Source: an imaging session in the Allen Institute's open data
# In a standing mouse, visual cortex dips and rebounds after a picture ends

A fifth of a second after a picture left the screen, activity fell together across the top 300 µm of this mouse's primary visual cortex. About 150 ms later it sprang back, although the screen was still blank. The cells did this on most flashes for an hour, provided the mouse stood still. Running or licking nearly abolished the rebound.

The mouse was also an impatient guesser, licking about every three and a half seconds. When it stood, each guess came with a brief change in cortical state. Guesses also postponed the next change of picture, so that one picture sometimes repeated for two minutes. Those long stretches show that the cells keep adapting far beyond the first few flashes.

## The circuit and the experiment

Layers 2 and 3 of primary visual cortex receive visual input from layer 4 and the thalamus and pass it to higher areas. Most of their neurons are excitatory and selective for particular image features. Inhibitory neurons among them, and in the sparse layer 1 above, help set how strongly they respond.

In this male mouse, nearly five months old, excitatory and inhibitory neurons alike carried a fast calcium indicator, jGCaMP8s, tethered to ribosomes to keep it in the cell body. Two-photon imaging followed 1,613 cells at eight depths from 42 to 311 µm, in one column 400 µm wide, about 9.5 times a second. Cell types could not be told apart. Activity is given as the percentage change in fluorescence (ΔF/F), and differences as percentage points.

One of eight natural pictures flashed for 250 ms every 750 ms, with grey in between. The mouse, head-fixed on a running disc, earned water by licking when the picture changed. On 129 occasions a flash was left out. By the protocol, this was the stage at which a trained mouse first meets a new set of pictures. Five minutes of grey screen came before and after the hour-long task, and ten repeats of a short film ended the session.

The mouse licked to 87 of 91 test changes, but also to 47% of repeats that came equally long after its previous lick. A block of one picture lasted a median of 41 flashes and up to 165. The mouse ran during a fifth of the flashes.

Of the cells, 576 (36%) rose by more than 10 points to at least one picture, and half of these to only one. A change doubled the mean activity of all cells, from 5.2% to 10.3%. Below, the "picture signal" is the activity of the cells that prefer the picture on screen, minus that of responsive cells that ignore it, with preferences taken from other blocks.

## 1. A shared dip and rebound follow the picture

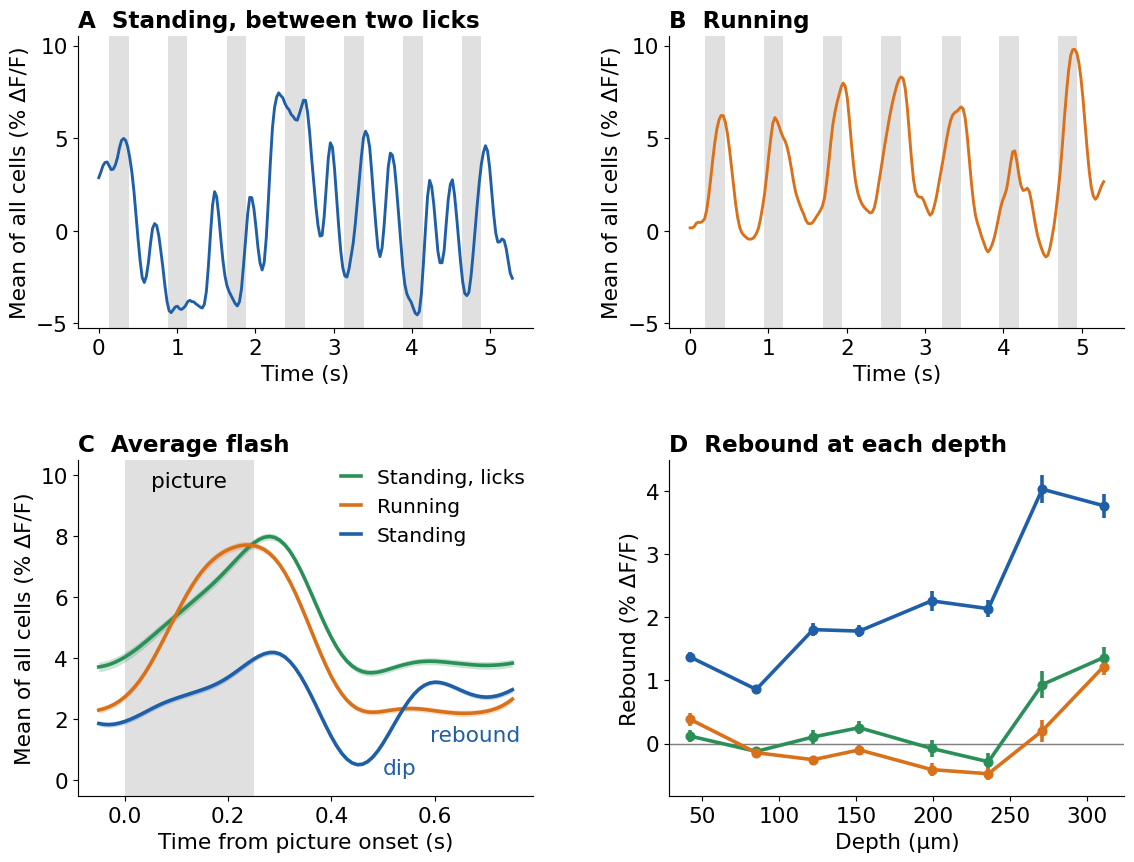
*Grey bars mark pictures. A is a pronounced example of standing and B an example of running. C and D average all flashes of each kind. Bands and error bars in all figures are standard errors.*

Over 1,837 flashes in which the mouse neither moved the disc nor licked, mean activity peaked at 4.2% just after the picture ended. It fell to 0.5% at 200 ms after the end and recovered to 3.2% at 350 ms. The two peaks lay about 0.3 s apart, like one cycle of a 3 Hz rhythm.

The rebound from dip to second peak, measured in short windows, averaged 2.3 points. It was positive on 80% of these flashes and significant in 56% of cells. The dip reached its bottom within about 20 ms of the same moment at all eight depths. The rebound grew from 0.9 points at 85 µm to 4.0 at 271 µm, though only twofold relative to each cell's noise. It followed all eight pictures and was strong in cells that ignored the picture just shown, so it is unlikely to be a replay.

Movement suppressed the rebound. It was about zero during running, 0.25 points when a standing mouse licked, and 0.35 when it fidgeted just after the picture ended. Only the deepest cells kept a sizeable part of it. The fall itself survived running: cells that ignored the picture still dropped, but regained only 0.3 points, against 2.1 in the still mouse.

Stray light from the screen would not depend on behaviour in this way, and brain motion should be least in a still animal. Blurred light from neighbouring cells does inflate the number of participants. With all surrounding fluorescence subtracted, the rebound was 1.4 points and remained significant in 30% of cells.

Other work has described visually evoked 3–5 Hz swings of membrane potential that make these neurons less responsive (Einstein and colleagues, 2017), and has tied such rhythms to the loop between thalamus and cortex (Nestvogel and McCormick, 2022). Here, the loss of visual drive may tip that loop into a brief pause, followed by a thalamic rebound burst. Neither voltage nor the thalamus was recorded, and because every picture lasted 250 ms, the trigger could also be its start.

The swing needed a push. When the next flash was left out, the average showed only one more shallow dip. On the grey screen, with the mouse equally still, power at 2.5–4.5 Hz was six to eight times lower, or three to four times discounting the average flash response. Similar oscillations have been reported as a mark of familiar stimuli (Journal of Neuroscience 41:2656, 2021). Here the rebound was already full-sized in the first block of each picture, at 2.5 points against 2.3 later.

## 2. In the standing mouse, each guess comes with a cycle of high and low activity

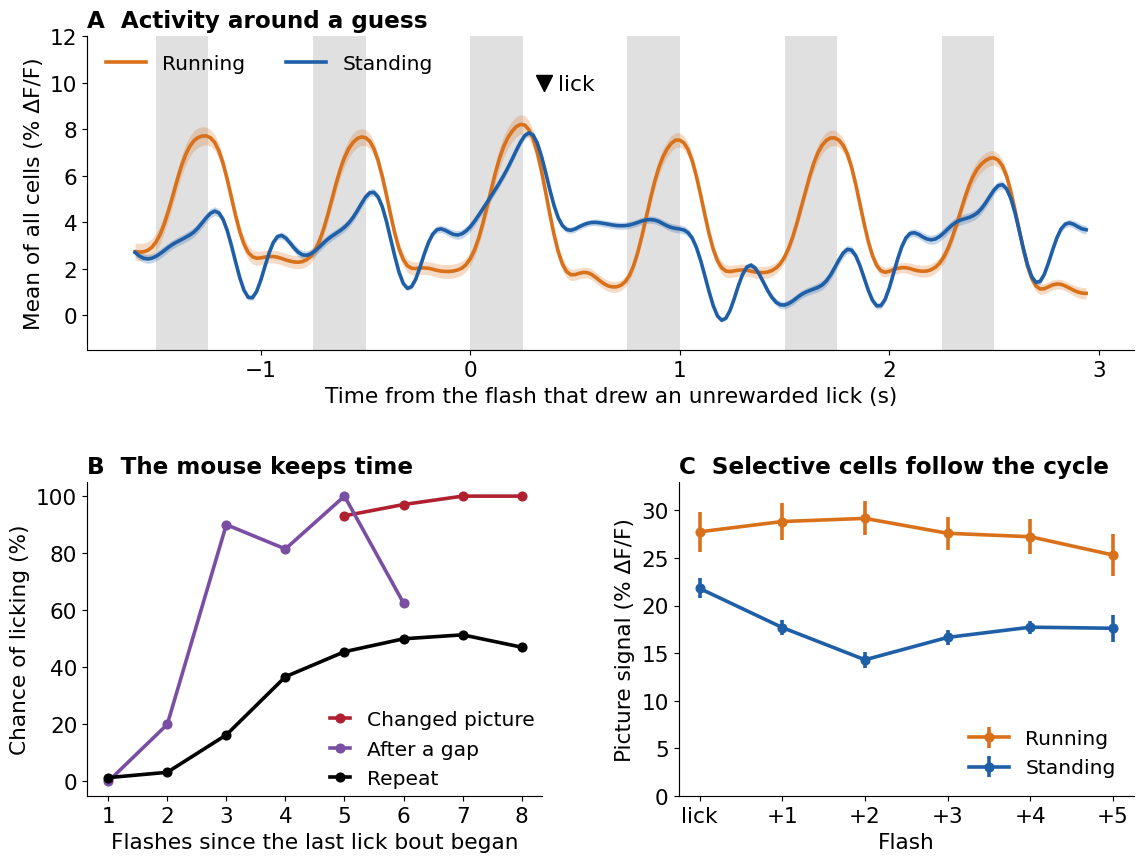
*In A, the triangle marks the typical moment of the lick. In C, later flashes are those without another lick.*

The mouse made 893 unrewarded lick bouts, at a median interval of 3.4 s. They were locked to the flashes, with 70% starting 250–450 ms after picture onset. The chance of licking to a repeat rose from 1% on the first flash after a bout to about 50% by the sixth.

In the standing mouse, the cells followed this cycle. Mean activity was 6.7% during the flash that drew a lick, and stayed above 3% through the usual dip. Two flashes later, activity during the picture was only 2.3%. By the fourth flash it had settled near 4.8%. The picture signal moved in step, from 22% to 14% and back to 18%, a swing too large to come from slight darkening of the tissue by blood. During running the cycle was absent: the picture signal stayed at 28–29% through the lick and the next two flashes.

Activity before a flash said little about whether the mouse would guess. Elapsed time, the picture and prior movement predicted licks on held-out flashes with a score of 0.73, where 0.5 is chance and 1 is perfect. Adding the cells' activity just before the flash gave 0.74, and their activity in its first 220 ms gave 0.76. The disc gave no warning in that interval. Even when it was motionless, early activity was 1.7 points higher on lick flashes than on comparable flashes without a lick.

The cortex therefore changed before any measured movement. An unusually large response might prompt the guess, or preparing to lick might enlarge the response. A plausible cause of the whole cycle is a pulse of arousal that accompanies each guess and then subsides, whereas running holds arousal high throughout. The low phase cost little information. The cells identified the picture on 99.5% of held-out flashes overall, and on 98% at the bottom of the cycle.

## 3. Selective cells keep adapting for at least half a minute

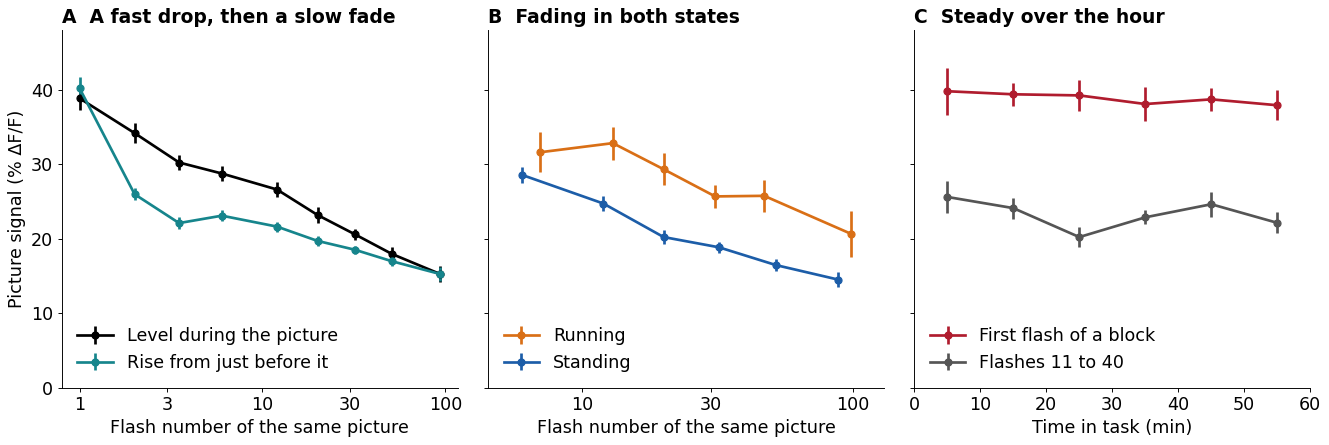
*Late points in A and B come from longer blocks only. In C, differences in strength between pictures have been removed.*

The picture signal was 39% on the first flash of a block, 28% on flashes 5 to 8, 20% on flashes 25 to 40, and 15% beyond flash 70. Calcium left over between flashes hides how abruptly this began. Measured from just before each flash, the rise shrank from 40 points on the first, which also drew the rewarded lick, to 26 on the second.

A slow fade followed. Within blocks, from the sixth flash on, each doubling of the number of repeats took away another 3.0 points in the standing mouse (95% interval 2.4 to 3.6). About half of this was a smaller rise, and half a lower level between flashes. The signal still lost 3.1 points between flashes 25–40 and 41–70 of the same block. Beyond flash 70, about 50 s in, 15 blocks showed no clear further change (−0.4 points, interval −2.3 to +1.6), so it may level off.

Fading excitement after a reward is an unlikely explanation. The slope was nearly the same during running, at 3.3 points per doubling, and cells that ignored the current picture showed no slow decline. Running added about 8 points to the picture signal, roughly half its value in the still mouse, without slowing the loss.

The decline ran almost entirely one way. Of the 576 strongly driven cells, 104 declined significantly and only three grew. After 30 repeats the median cell kept 44% of its first response. This differs from the response to a step in contrast, where about as many cells in this area gain sensitivity as lose it (Heintz and colleagues, 2022).

Recovery was also slow. In the 12 blocks where a picture returned within 45 s, its opening flashes evoked 82% of their usual signal. After 45 to 120 s away they evoked 98%.

A sharp drop followed by a long fade suggests several processes with different time constants. Synaptic depression could supply the fast part, and slow potassium currents or accumulating inhibition the rest. The recording cannot separate these, nor exclude adaptation inherited from the retina or thalamus.

## 4. The hour leaves little trace on response size or preference

New pictures might be expected to lose their force as they become familiar. Over this hour they barely did. The picture signal on the first flash of a block was 40% in the first ten minutes and 38% in the last ten. Its trend was −2.6 points per hour, with an interval from −8.8 to +4.3. Responses to repeats showed no clear decline either. The very first flash of each picture evoked on average 1.1 times the signal of its later returns, with wide scatter.

Preferences were nearly as steady. Among strongly responding cells, 74% preferred the same picture in both halves of the hour, against 18% by chance. Alternating blocks, which share the same stretch of time, agreed in 80%. Most apparent switching was therefore ordinary variability, leaving room for a small true drift. The focal planes moved by less than 4 µm.

Other work finds that familiar pictures drive these layers less than new ones (Garrett and colleagues, 2020). In this mouse, several hundred flashes of each picture brought no detectable reduction. A reasonable guess is that it needs days or sleep, and is separate from the adaptation within blocks.

## 5. Cells that answer a missing flash also answer a lasting blank

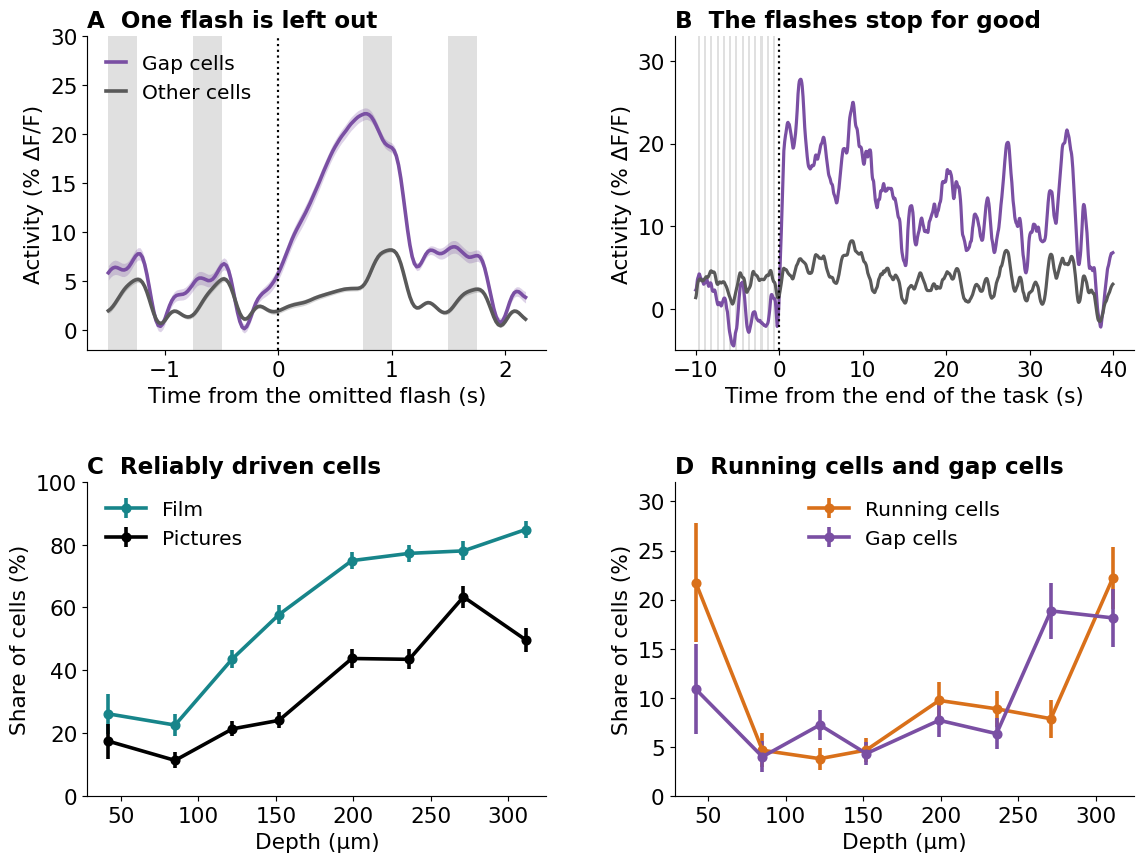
*In A, cells were chosen on half of the omissions and are shown on the other half. B is a single event. D counts gap cells by a fixed rise, which favours deep planes.*

When a flash was left out, 145 cells (9%) climbed by more than 10 points during the gap. These "gap cells" rose by 17 points on average, and by 16 on omissions not used to choose them. They rose when the mouse neither ran nor licked, and 117 cells met the criterion with all surrounding fluorescence removed.

Such activity could signal a violated expectation, but several observations favour something simpler. The climb began from the dip after the previous picture, before the missing flash was due. It averaged 15 to 18 points whichever picture had been expected. When the flashes stopped for good, the same cells went from about zero to 18–21% and stayed there for ten seconds. They were still at 10% half a minute later. Even before the task began, 83% of them were more active on the grey screen than they later were among the flashes, compared with 61% of other cells.

These cells behave as though the stream of flashes holds them down and a longer blank releases them. Their level in a gap exceeded their settled level on grey, so the release includes an overshoot, and a contribution from expectation remains possible.

Inhibitory VIP neurons are known to ramp up during omissions, though mainly among familiar pictures (Garrett and colleagues, 2020). The ramps here occurred with a new set. Large ones were commonest in the two deepest planes, at 18–19% of cells, but signals there are larger and noisier. Dependable ones were commonest in layer 1, where nearly all neurons are inhibitory. There, 21 of 46 cells rose by more than half their gap-to-gap standard deviation, against 8–9% at 85–271 µm and 20% at 311 µm. Nearly half of the gap cells were strongly driven by some picture, so some may be excitatory.

The flash after a gap landed on this raised activity and brought the population to 9.3%, close to the 10.3% of a real change. The mouse treated it much like one. At least three flashes after its last unrewarded bout, it licked to 86% of these flashes, against 32% of ordinary repeats and 12% of the gaps themselves.

## 6. Visual drive strengthens with depth

Cells near the top of layer 2 were seldom driven by the pictures. Counting a cell as reliable when its best response exceeded half its flash-to-flash standard deviation, the share rose from 11% at 85 µm to 63% at 271 µm, and was 50% at 311 µm. The film gave a similar ordering, with 23% of cells responding repeatably at 85 µm and 85% at 311 µm. About half of the cells that were unreliable for the pictures did follow the film, so many had probably not been shown what they prefer.

These shares exclude surrounding fluorescence, which otherwise makes most cells at every depth seem to follow the film. The picture gradient held either way, and among cells of similar brightness. It fits the known anatomy, in which deeper cells lie closer to the input from layer 4 and the thalamus. It may be exaggerated, because inactive cells are harder to find in the blurrier deep planes.

Across the cortical surface, preferences were intermingled. Cells 20–40 µm apart shared a favourite picture in 18% of pairs, and cells 150–250 µm apart in 17%.

## 7. A small set of cells tracks running with or without pictures

During the task, 139 cells (9%) followed second-by-second running speed with a correlation above 0.3. Only six opposed it that strongly. Movement of the focal plane should brighten some cells and dim others, so it is a poor explanation for this one-sided result.

These cells did not need the pictures. During the task they rose from 0.7% in the standing mouse to 14% in the running mouse, and on the grey screen from 2.6% to 14%. The picture-driven cells gained nothing from running on the grey screen, falling from 5.1% to 3.5%. Running thus excited one small group regardless of the display, while raising the larger group only when there was something to see.

Running cells were concentrated at both ends of the column. They made up 10 of the 46 cells in layer 1, 4% of cells at 85–152 µm, and 22% at 311 µm. Thirty-nine were also gap cells, three times the chance overlap.

VIP and parvalbumin interneurons are known to follow running even in darkness (Pakan and colleagues, 2016). Many running cells here may therefore be interneurons, perhaps driven by the same arousal or motor input that suppresses the rebound. Below layer 1, their identity is a guess.

## What remains open

All of this comes from one column in one mouse on one day. No pupil or gaze measurements were available, so arousal is inferred from running and licking. Eye or face movements could contribute to the changes around licks. There was no session with familiar pictures for comparison, so none of these effects can be credited to novelty itself.

